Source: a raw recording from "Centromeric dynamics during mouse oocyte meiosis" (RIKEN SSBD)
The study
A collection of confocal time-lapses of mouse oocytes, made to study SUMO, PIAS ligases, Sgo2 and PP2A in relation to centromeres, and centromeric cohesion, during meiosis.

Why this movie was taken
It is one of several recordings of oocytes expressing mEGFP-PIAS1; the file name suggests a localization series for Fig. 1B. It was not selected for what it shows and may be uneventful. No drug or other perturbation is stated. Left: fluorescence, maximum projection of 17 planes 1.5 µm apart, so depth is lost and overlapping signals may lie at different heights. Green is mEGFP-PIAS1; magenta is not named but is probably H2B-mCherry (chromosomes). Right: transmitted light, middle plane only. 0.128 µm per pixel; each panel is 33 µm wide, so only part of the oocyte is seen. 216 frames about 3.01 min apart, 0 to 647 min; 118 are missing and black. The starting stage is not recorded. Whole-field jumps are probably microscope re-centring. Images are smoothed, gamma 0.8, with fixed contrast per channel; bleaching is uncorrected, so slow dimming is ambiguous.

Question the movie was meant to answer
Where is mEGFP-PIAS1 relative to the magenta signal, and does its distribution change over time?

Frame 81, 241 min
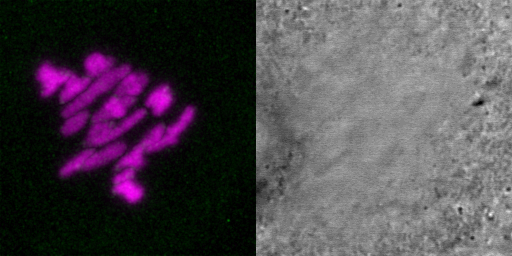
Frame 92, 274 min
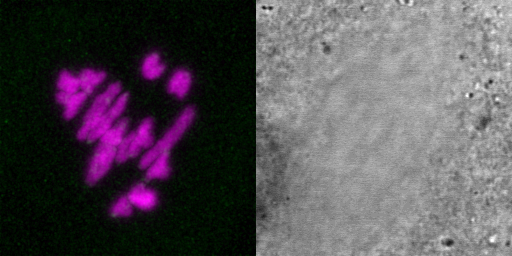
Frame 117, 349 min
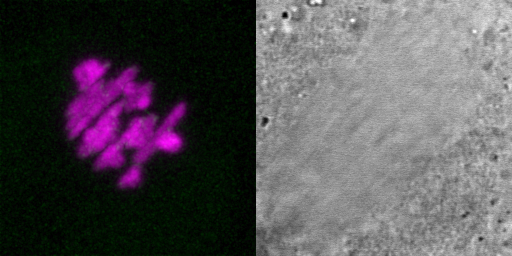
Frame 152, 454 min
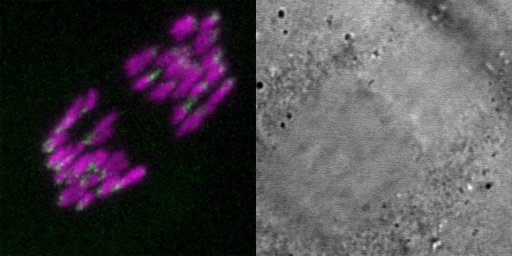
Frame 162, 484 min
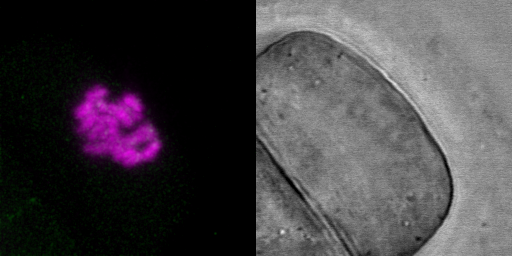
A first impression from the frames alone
MEGFP-PIAS1 returns to intact bivalents an hour or more before anaphase I. Seen: after near-complete loss at nuclear breakdown, faint specks lie on chromatin by 325-349 min, strengthen from 382 min, and form more than thirty foci at 394-427 min, while the homologues are still one band. Cytoplasmic signal is flat from 385 to 427 min. Inference: a drop in CDK1 activity at anaphase cannot start this recruitment, and higher reporter level alone explains it poorly. A slowly made binding site, a phosphorylation change in metaphase I or a late-arriving partner could.

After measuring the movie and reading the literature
PIAS1 gathers before chromosome pairs separate, sometimes
In two of three mouse egg cells that could be judged, a tagged SUMO enzyme, PIAS1, began gathering in dots on still-joined chromosome pairs about 45 to 100 minutes before they separated, while the loose enzyme around them changed little; in the third cell the dots came only about 70 minutes after separation, and the cause was not tested.

Three things first. One of three judgeable oocytes goes against the finding. The tests that would name a cause (endogenous PIAS1, mEGFP alone, oocytes held in metaphase I, a CDK1 read-out, a centromere marker) cannot be run on these movies. The source paper could not be read.

PIAS1 is a SUMO ligase. The question is whether tagged PIAS1 returns to chromosomes before homologues part. In this oocyte it does. Foci in the single metaphase band rise from about 20 at 325-355 min to 37 at 421 min, against 0-2 expected from background; separation falls between 427 and 454 min. Specks before about 370 min are a weak baseline, present since nuclear breakdown, that grows with the free reporter. The departure is at 380-394 min: bound over free goes from about 1.1 to 2.8 with free near 6.1-6.3. Foci lie toward bivalent ends in six of seven frames; frame 132 fails. That they are centromeric is inferred.

L2 repeats it: nothing until about 420 min, a sustained rise from 437, over 40 foci by 490, in a plate that splits near 540. Free signal rises about 1.3-1.5-fold. L3 does not: no foci through separation at about 430 min, then a rise from about 500, which shows that the measure works there. One PIAS4 cell shows no such rise.

Could processing make this? Maximum projection overlays depths, so focus counts and positions are approximate and free signal is biased upward; contrast floors are unknown, so absolute ratios and levels between movies are uncertain. Neither turns a blank plate into bright dots while red intensity and sharpness stay level. Missing frames blur the main anaphase time by ±13 min. A brightening near 365-370 min in all three movies is probably illumination.

So in two cells binding rises faster than amount. The reason is untested. A gradual CDK1 fall is possible, since mouse oocytes begin destroying cyclin B1 about 3 h before anaphase (PMC6416240); the first reader excludes only an abrupt one. Onset relative to anaphase is -46, -101 and +70 min, a spread of 171 min, against 106 min in elapsed time, so a clock from breakdown fits at least as well. L3's apparently lower reporter level leaves a threshold open.

The nearest paper opened, PMC12436617, cites Ding et al. 2018 for a PIAS role after anaphase I. Bulk SUMO-2/3 is already on metaphase I chromosomes (PMC11496499). What may be new is only the timing, in two of three cells expressing a tagged protein, and Fig. 1B of the unread source may already show it.

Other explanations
1. More reporter (mass action). Against: bound/free goes from 1.1 to 2.8 (main) and 0 to 4.2 (L2) with free nearly constant. For: fits the main-movie specks before about 360 min, and PIAS4, where bound and free rise together (both 0.20 per h). About 0.07 as whole cause in main and L2.
2. Concentration threshold or cooperative assembly. For: L3 has the lowest free level (3.9 units against 6.1 main and 5.3-6.7 L2; scales differ per movie, and the noise-based correction is rough). Against: L3 gains foci later with free unchanged near 3.7; L2 sat at 4.6-5.3 from -180 to -120 min without foci, though the 5.3 partly reflects the illumination step. About 0.2.
3. Clock from nuclear breakdown. Onsets 394, 437, 500 min, breakdown about 20-50 min in each: spread about 106 min, against about 171 min relative to anaphase. Tighter than anaphase when L3 is counted. About 0.35.
4. SUMO-dependent recruitment: bulk SUMO-2/3 is already on chromosomes from breakdown through metaphase I (PMC11496499), so bulk arrival is not an obvious trigger; local substrates remain possible.
5. Imaging artefact (focus, bleed-through, scaling, projection): red steady, foci off the red maximum, null near zero. About 0.03. A tag or overexpression effect is not excluded.

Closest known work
Nearest opened: PMC12436617 (passages), which reports Ding et al. 2018 as showing SUMO and PIAS are needed for pericentromeric cohesin after anaphase I. Same ligase family, place and cell; it gives no PIAS1 timing. Left as possibly new: the rise on intact bivalents in 2 of 3 cells.
Ding et al. 2018: no PMC copy found, not opened; same reporter and probably the same movies.
PMC11496499 (opened, passages): SUMO-2/3 on mouse oocyte chromosomes from breakdown through metaphase I; fixed cells, no PIAS1 timing.
PMC9194678 (opened, passages): SUMO at pericentromeric heterochromatin in growing oocytes; no PIAS1 in meiosis I.
PMC6416240 (opened, passages): cyclin B1 and CDK1 timing in mouse meiosis I; no SUMO.
PMC8013787 (opened, passages): cohesin deprotection at meiosis II; nothing on SUMO found.
PMC4268692 (abstract only): in C. elegans, SUMO conjugates rise on chromosomes in metaphase through PIAS GEI-17 and fall in anaphase; same metaphase rise, opposite anaphase behaviour.
PMC5222697 (abstract only): GEI-17 in the C. elegans oocyte ring complex; different site.
PMC1762334 (abstract only): human PIASγ needed for sister separation; other paralogue and cell.

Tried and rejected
Peak counting at a fixed low threshold gave about 50-60 at all times; replaced by an area-matched null. Onset at 325-349 min: rejected, bound/free equals baseline. Strict lock to anaphase: rejected by L3. Photon-noise scaling between movies: non-linear, rough only. FigS1A L12 as replicate: too dim. PIAS3 as a control: never left the germinal vesicle. Polar body foci: main set at 484-536 min is dim while oocyte chromosomes at 554 min are bright; not pursued.

